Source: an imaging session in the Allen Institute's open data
# Interneurons with a hole in their receptive field

A neuron in primary visual cortex (V1) is expected to respond best to the spot in the visual field that its piece of cortex represents. In the mouse described here, about one inhibitory neuron in five did not. On average, a stimulus on the spot excited these cells for a tenth of a second and then turned them down. Three quarters of them were excited instead by a ring roughly 25° away; the rest had only the hole. In layer 1, about half of the recorded cells had such a hole.

The ring belonged to a wider division within the inhibitory population. Large, high-contrast gratings quietened more than half of the interneurons, ring cells especially, while a small, deeper group stayed strongly active. Moving dots recruited most of the population. Across these conditions, the stimulus determined which inhibitory cells were active as well as how active they were.

## The circuit and the experiment

Cortical interneurons inhibit both excitatory cells and one another. Other work has described their main families. Parvalbumin (PV) cells inhibit cell bodies and broadly follow local excitatory activity. Somatostatin (SST) cells inhibit dendrites and tend to favour large stimuli. Cells expressing vasoactive intestinal peptide (VIP) inhibit SST cells and are inhibited in return. Layer 1, where feedback from other areas arrives, has its own interneurons, many of which express the marker NDNF.

In this Allen Institute OpenScope session, a five-month-old female mouse expressed the calcium indicator jGCaMP8s in inhibitory neurons of all families. The families cannot be told apart here, so every assignment of a cell type below is a guess. Eight planes, from 35 to 345 µm deep, were imaged about 11 times a second through one 400 µm wide column of V1. They held 524 cell bodies once probable duplicates between planes were excluded. Activity is given as percent change in fluorescence (ΔF/F).

The mouse had no task. It saw 12 minutes of small grating patches, each shown for a quarter of a second at one of 81 positions. After a ten-second gap came two minutes each of full-field drifting gratings, grey screen and black screen, and then 51 minutes of moving dots in a central disc and its surround. The mouse ran for 82% of the session, typically at 46 cm/s, so this is mainly a description of cortex during fast locomotion.

## Receptive fields change from spots to rings towards the surface

Nearly all the interneurons (93%) were sensitive to patch position. The neuropil, the mesh of labelled axons and dendrites between them, carried an orderly map of visual space. That map gives each cell a "home position", the spot represented by the tissue around it.

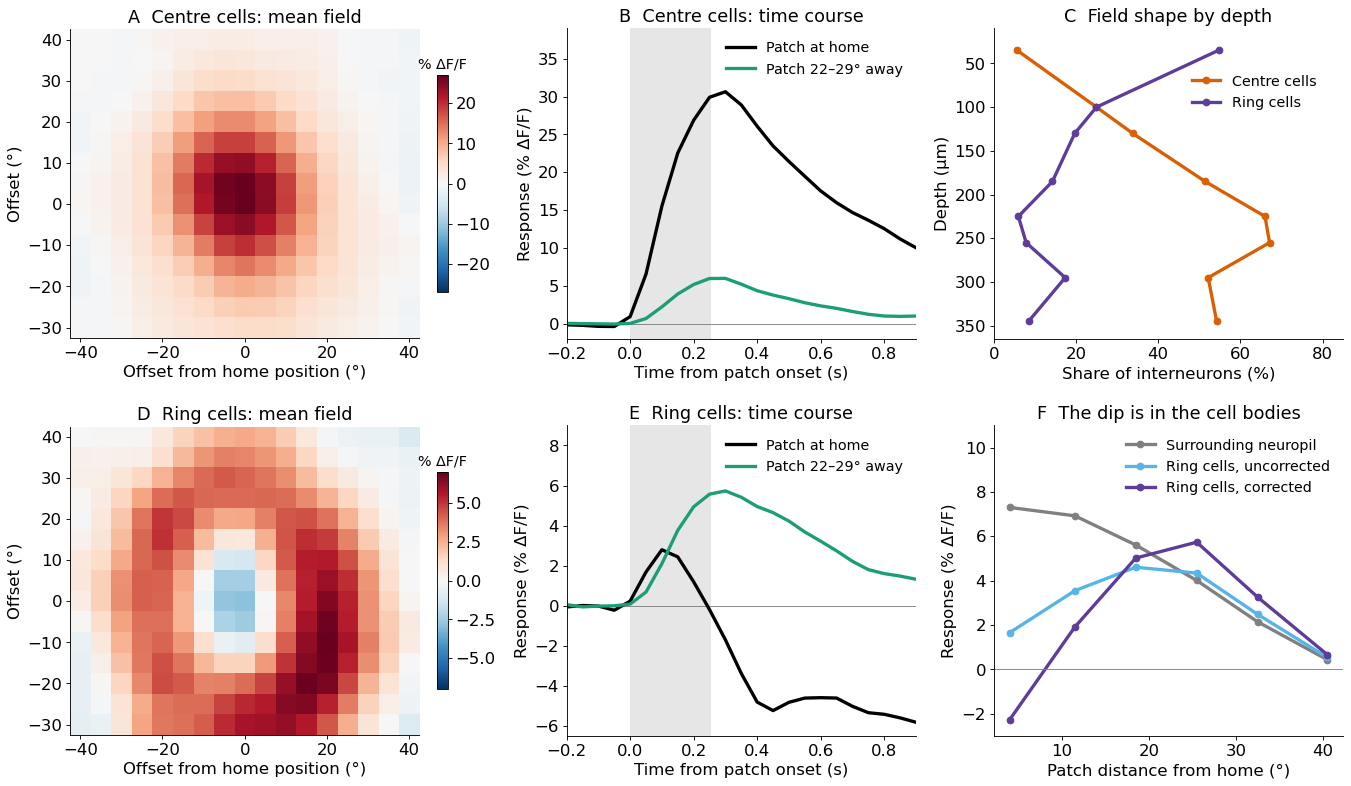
In 234 cells (45%), patches at home evoked clearly more activity than patches 15–30° away. These centre cells had conventional fields (A, B), with a median width of 33° at half height, a figure that includes the blur from the patch itself. Their fields lay a median of 3° from home, and their response peaked at 31% ΔF/F after 0.3 s.

In 98 cells (19%), the preference was reversed; chance would produce about three such cells. As a group, these ring cells responded best 22–29° from home, with a modest peak of about 6% (D, E). About three quarters were significantly excited by the ring, often lopsidedly. The others, which included about 40% of those in layer 1, had a hole with no clear ring around it. The remaining 192 cells fell between centre and ring cells, which are best regarded as the ends of a continuum.

Depth strongly predicted field shape (C). Ring cells made up 55% of the cells at 35 µm, 22% at 100–130 µm and 11% at 185 µm and below. Centre cells ran the other way, at 6%, 29% and 58%.

The hole developed over time. A patch at home first raised ring-cell activity, to about 3% at 0.1 s. The response then reversed, crossed zero at 0.25 s and reached −5% at 0.45 s, relative to trials with distant patches. The fall was much deeper in cells with only a hole (−12%) than in those with an excitatory ring (−2%). Excitation from the ring showed no such reversal.

The shape was reliable: of 63 ring cells identified from half of the trials, all kept their preference in the other half. The hole appeared with all three patch orientations and during both fast running and near rest. It also shifted with the cell's place in the cortical map (rank correlation 0.75), about 70% as far as the map predicted.

Subtracting a centre-peaked neuropil signal could create a false hole. Yet 60 cells had a significant dip with no subtraction at all, including about 40% of the layer 1 cells, while none of the 524 neuropil regions had one (F). The reversal also remained, though it came later, at 0.4 s. The superficial holes are therefore secure. The deep ones are less so, since only 11 of 36 met this stricter test.

The probable mechanism is broad excitation combined with narrower, slightly later inhibition. SST cells are a good candidate for the inhibition. In auditory cortex they strongly inhibit layer 1 NDNF cells, whereas PV and VIP cells do not (Abs et al., 2018, Neuron). The broad excitation could come from horizontal axons or from higher visual areas. Neither connection was measured here.

## Large gratings quieten most of the inhibitory population

A strong stimulus covering the screen might be expected to recruit the most inhibition. Instead, it produced the lowest sustained interneuron activity of any stimulus block. At matched running speeds of about 35 cm/s, the population averaged 29% ΔF/F during patches, 25% on the grey screen and only 7% during gratings. That was lower even than the 15% seen when the mouse stood still in front of the grey screen.

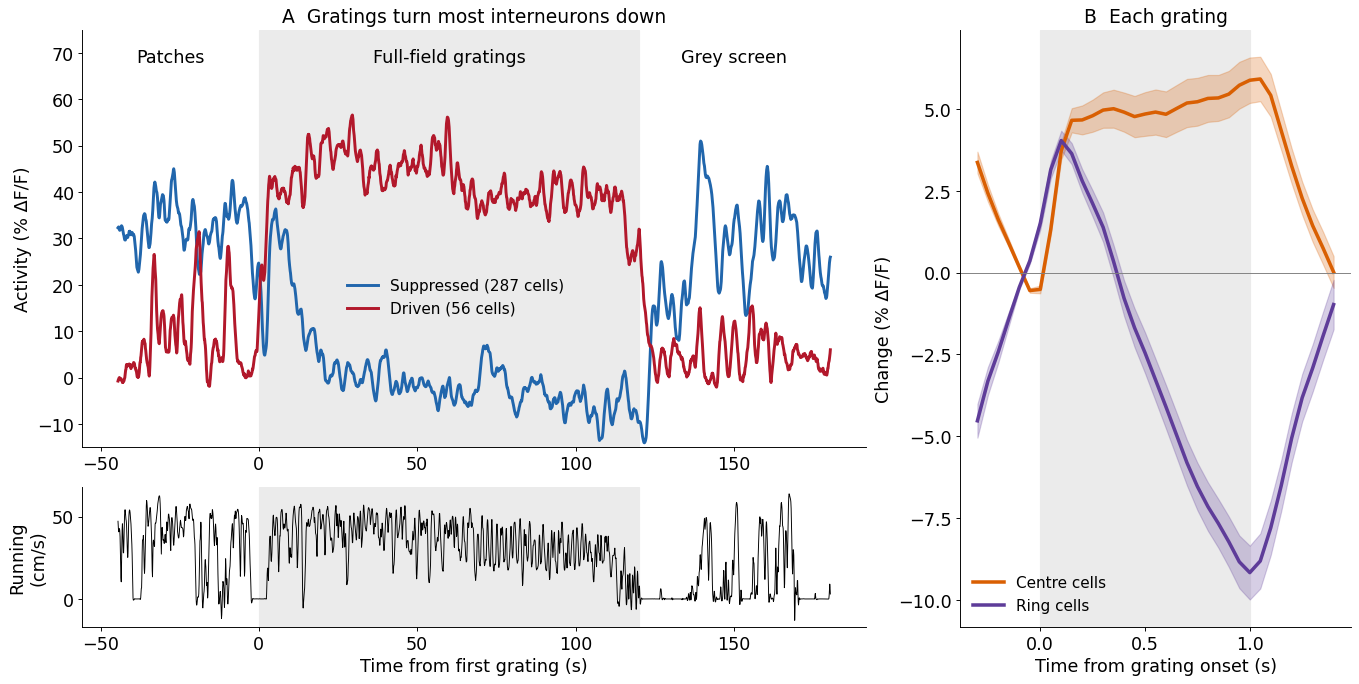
In 287 cells (55%), activity during gratings lay at least five percentage points below its level both before and after the block (A). Equivalent stretches of the dot period typically yielded 24 such cells, and never more than 126. The fall was also present without neuropil subtraction. These cells dropped within the first two gratings, rebounded as the mouse started to run, and then sank with a time constant of about 9 s. They began to recover within seconds of the last grating, while the mouse was standing still.

Fifty-six cells (11%) moved the opposite way and stayed high for almost the whole block. Slow fluctuations alone could produce a group of that size, but 55% of these cells also rose significantly with the individual gratings, against 20% of other cells. They were a distinctive set: 44 lay deeper than 200 µm, and 46 were centre cells.

Field shape predicted the response to each grating (B). Ring cells climbed during each gap and for the first tenth of a second of the grating, then fell until it ended. This fall was significant in 69% of ring cells and only 10% of centre cells. Across all cells, preference for the home position correlated with the grating response at 0.57, and the relation held within every plane. The mouse tended to slow during each grating, but ring cells also fell on trials when it sped up.

In other work, high-contrast gratings drive SST cells and suppress VIP cells (Millman et al., 2020, eLife). They also suppress the Sncg family of interneurons, increasingly so as they get larger (Bugeon et al., 2022, Nature). A plausible reading is that the deep, driven minority consists largely of SST cells that hold down the other interneurons. However, 40% of centre cells also sank over the block, so a general loss of excitatory drive through surround suppression and adaptation probably contributes. The block occurred only once, and waning arousal could account for part of the slow decline.

## Moving dots switch the column between two patterns

Dots had a very different effect from gratings. They excited 86% of the interneurons and suppressed 7%, in a cycle of about one second on and half a second off. The response did not wear out over 2,024 trials. The record of which dot pattern appeared on each trial is missing, so tuning to direction and coherence cannot be measured. The cells nevertheless revealed two sharply distinct kinds of trial.

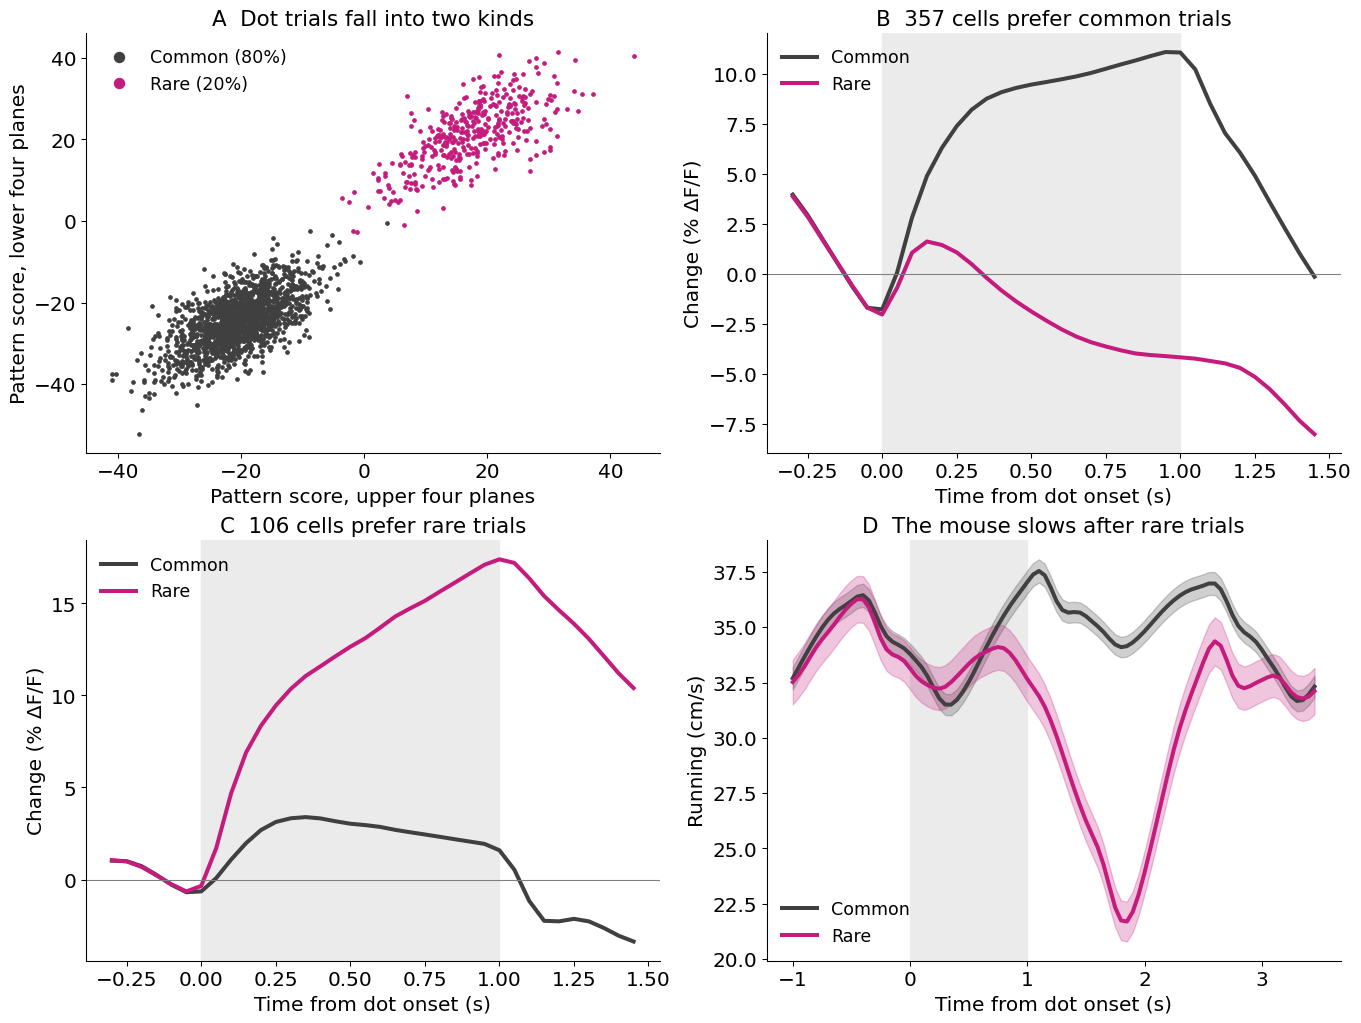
A rare pattern of activity occurred on 395 trials (19.5%), scattered through the block, and a common pattern on the rest. The upper four planes and the lower four, considered separately, agreed on the kind of trial 99.8% of the time (A).

Most cells, 357 in all, preferred common trials. On rare trials they gave only a brief onset response and then declined (B), largely because their response to the previous trial was still fading. Another 106 cells preferred rare trials and kept climbing for the full second (C). This preference was found in 30% of cells below 200 µm and 11% of those above. Its prevalence is uncertain, because only 48 cells showed it significantly without neuropil subtraction.

The split only loosely followed the earlier divisions. Ring cells changed by +4.5% on common trials and −3.5% on rare ones. The grating-driven cells doubled their mean response on rare trials, from 5% to 10%, but this advantage reversed without neuropil subtraction. Of those 56 cells, 29 preferred rare trials and 22 preferred common ones.

The two patterns almost certainly reflect different stimuli. They separated within about 0.1 s of dot onset, running speed beforehand was the same, and both occurred whether the mouse ran steadily or stood still.

The rare trials were probably those with dots in the central disc alone. On these trials, neuropil representing the middle of the screen responded by 5.3%, whereas neuropil representing positions more than 14° away responded by 0.1%. On common trials both regions responded, by 7.4% and 8.8%. If this inference is right, many cells preferred common trials simply because the disc missed their home position. That preference was found in 83% of cells with homes more than 14° out, against 55% of those within 7° of the middle. Even in the middle, though, the mean response was larger on common trials (6.5% against 4.7%), so surrounding dots did not seem to suppress these cells. The decline of ring cells on rare trials was not a clear counterpart of their hole: it was about −6% in cells with outlying homes and near zero in those within 10° of the middle.

## The rare pattern often precedes a pause in running

The mouse reacted to the difference between trials, although nothing was at stake (D). Between 1.5 and 2.1 s after the onset of a rare trial it ran at 24 cm/s, against 35 cm/s after a common one. When already running, it came to a near halt after 42% of rare trials and 23% of common trials.

The interneurons distinguished the trials about 0.8 s before running speed did, so the slowing cannot have produced the neural split. The reaction lasted throughout the block: the speed gap was 10 cm/s in the first quarter and 9 cm/s in the last. Halts became less frequent as the mouse came to run faster, but they did so after both kinds of trial, from 53% to 24% after rare ones and from 27% to 17% after common ones. The cells preferring rare trials also responded just as strongly at the end as at the start (14.7% against 14.4%).

One guess is that an isolated moving patch resembles an object and prompts a pause, whereas wide-field motion resembles the flow that accompanies running. The recording does not show that V1 causes the pause.

## Running raises activity and amplifies the centre response

During dots, 88% of the interneurons were more active when the mouse ran and 5% were less active. The median increase across cells was 12 percentage points. The effect was least widespread in the deepest plane, where 69% of cells increased. Brain movement is an unlikely explanation, because the diffuse neuropil, which a small shift of focus should barely affect, also brightened by 8%.

On blank screens the effect was about half as large and less uniform, with 65% of cells moving upward, although this estimate rests on only 46 s of stillness. Such dependence on visual context agrees with earlier studies of identified interneurons (Pakan et al., 2016, eLife; Dipoppa et al., 2018, Neuron).

Running also strengthened visual responses. The response of centre cells to a home patch grew from 17% near rest to 26% during fast running, which would fit a gain increase on the local visual input. The response of ring cells to their ring showed no clear change, at 5.3% and 5.5%, but the mouse rested too little during patches to exclude a similar gain.

## The groups persist without a stimulus

Interneurons fluctuated together in front of blank screens. With the effects of running removed, pairs in different planes had a mean correlation of 0.11. It fell from 0.14 for cells less than 75 µm apart horizontally to 0.08 for cells more than 250 µm apart.

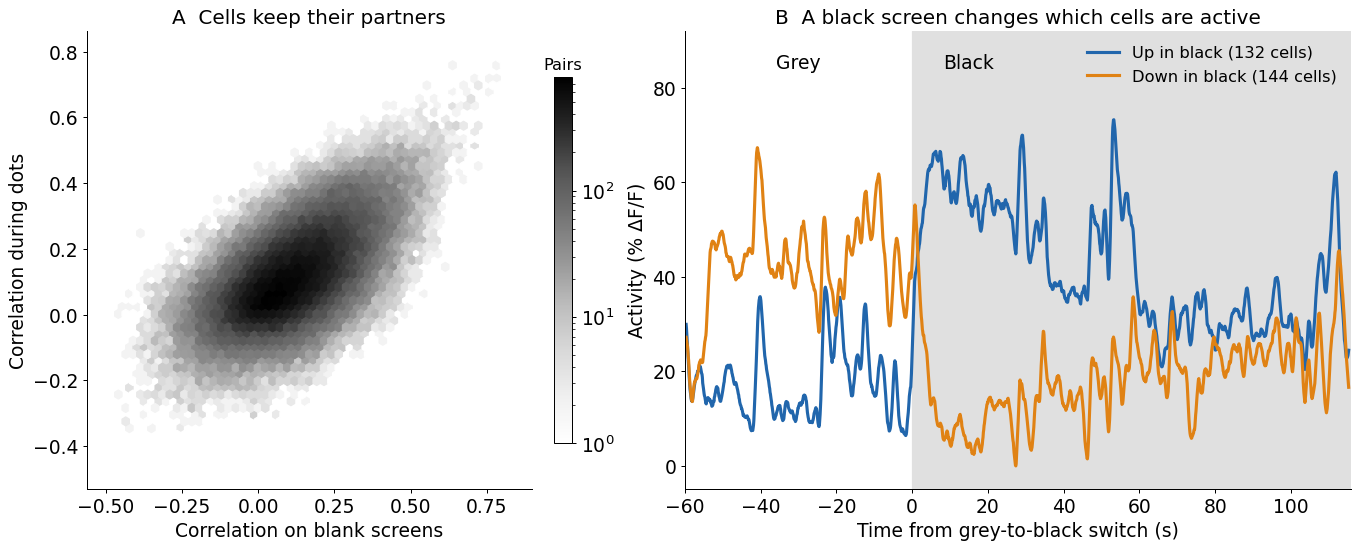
Cells kept their partners when the stimulus returned (A). A pair's correlation on blank screens predicted its trial-to-trial correlation during dots, with a coefficient of 0.60 against zero for time-shifted traces. Much of the average correlation was a column-wide signal shared with the neuropil, and removing that signal lowered the mean to 0.02. The pattern of specific partnerships survived, with a coefficient of 0.42.

Field shape was visible in this spontaneous activity. Ring cells correlated with other ring cells at 0.13 and centre cells with other centre cells at 0.12, but mixed pairs reached only 0.08. Depth did not explain the gap. The grating-driven cells were only weakly coupled, both to ring cells (0.04) and to one another (0.06). Ring and centre cells may therefore have partly different standing sources of input. They did not show the anticorrelation that a simple seesaw of mutual inhibition would predict, although shared excitation could mask it.

The blank screen was not a single resting condition either (B). When grey changed to black, the population mean moved by only a point or two. Underneath that steady mean, 132 cells rose and 144 fell by more than 15 points over the next half minute. The largest exchange within any one block, about 100 cells each way, came when the mouse broke into a long run; at the switch to black its speed changed little. The exchange took a few seconds and had partly relaxed a minute later. Sustained input from the retina's light-on and light-off pathways could explain it, whereas stray screen light could not move cells in opposite directions. There was only one such switch, so an accompanying change in arousal remains possible.

## One stimulus leaves only a short trace

The previous stimulus mattered little beyond a few seconds. Centre cells responded about 10–20% less to a home patch if another had appeared there within the preceding second, and no reduction was detectable by 1.5 s. This is weak evidence for brief adaptation, because the effect was only about twice its uncertainty.

After a rare dot trial, the cells preferring it were still 8 points above their usual level during the next trial, but only 1 point above during the trial after that. The majority group was about 6 points below its usual level on the next trial. Slow clearance of calcium could account for much of this carry-over.

## What this suggests about the circuit

In this one column of one mouse, interneurons at different depths carried different spatial messages. Most deeper cells reported a stimulus at the column's own position. Many superficial cells were turned down when a stimulus fell on the column itself, and most of those were excited when it fell nearby.

What that does to excitatory neurons depends on the ring cells' targets, which were not observed. If they inhibit the dendrites in layer 1, a small object would release those dendrites in its own column while inhibiting them in neighbouring columns, opening a local window for feedback. If they mainly inhibit other interneurons, the effect could be the reverse. The proposed origin of the hole is directly testable: silencing SST cells should fill it in, while sparing the first tenth of a second of excitation and the ring around it.

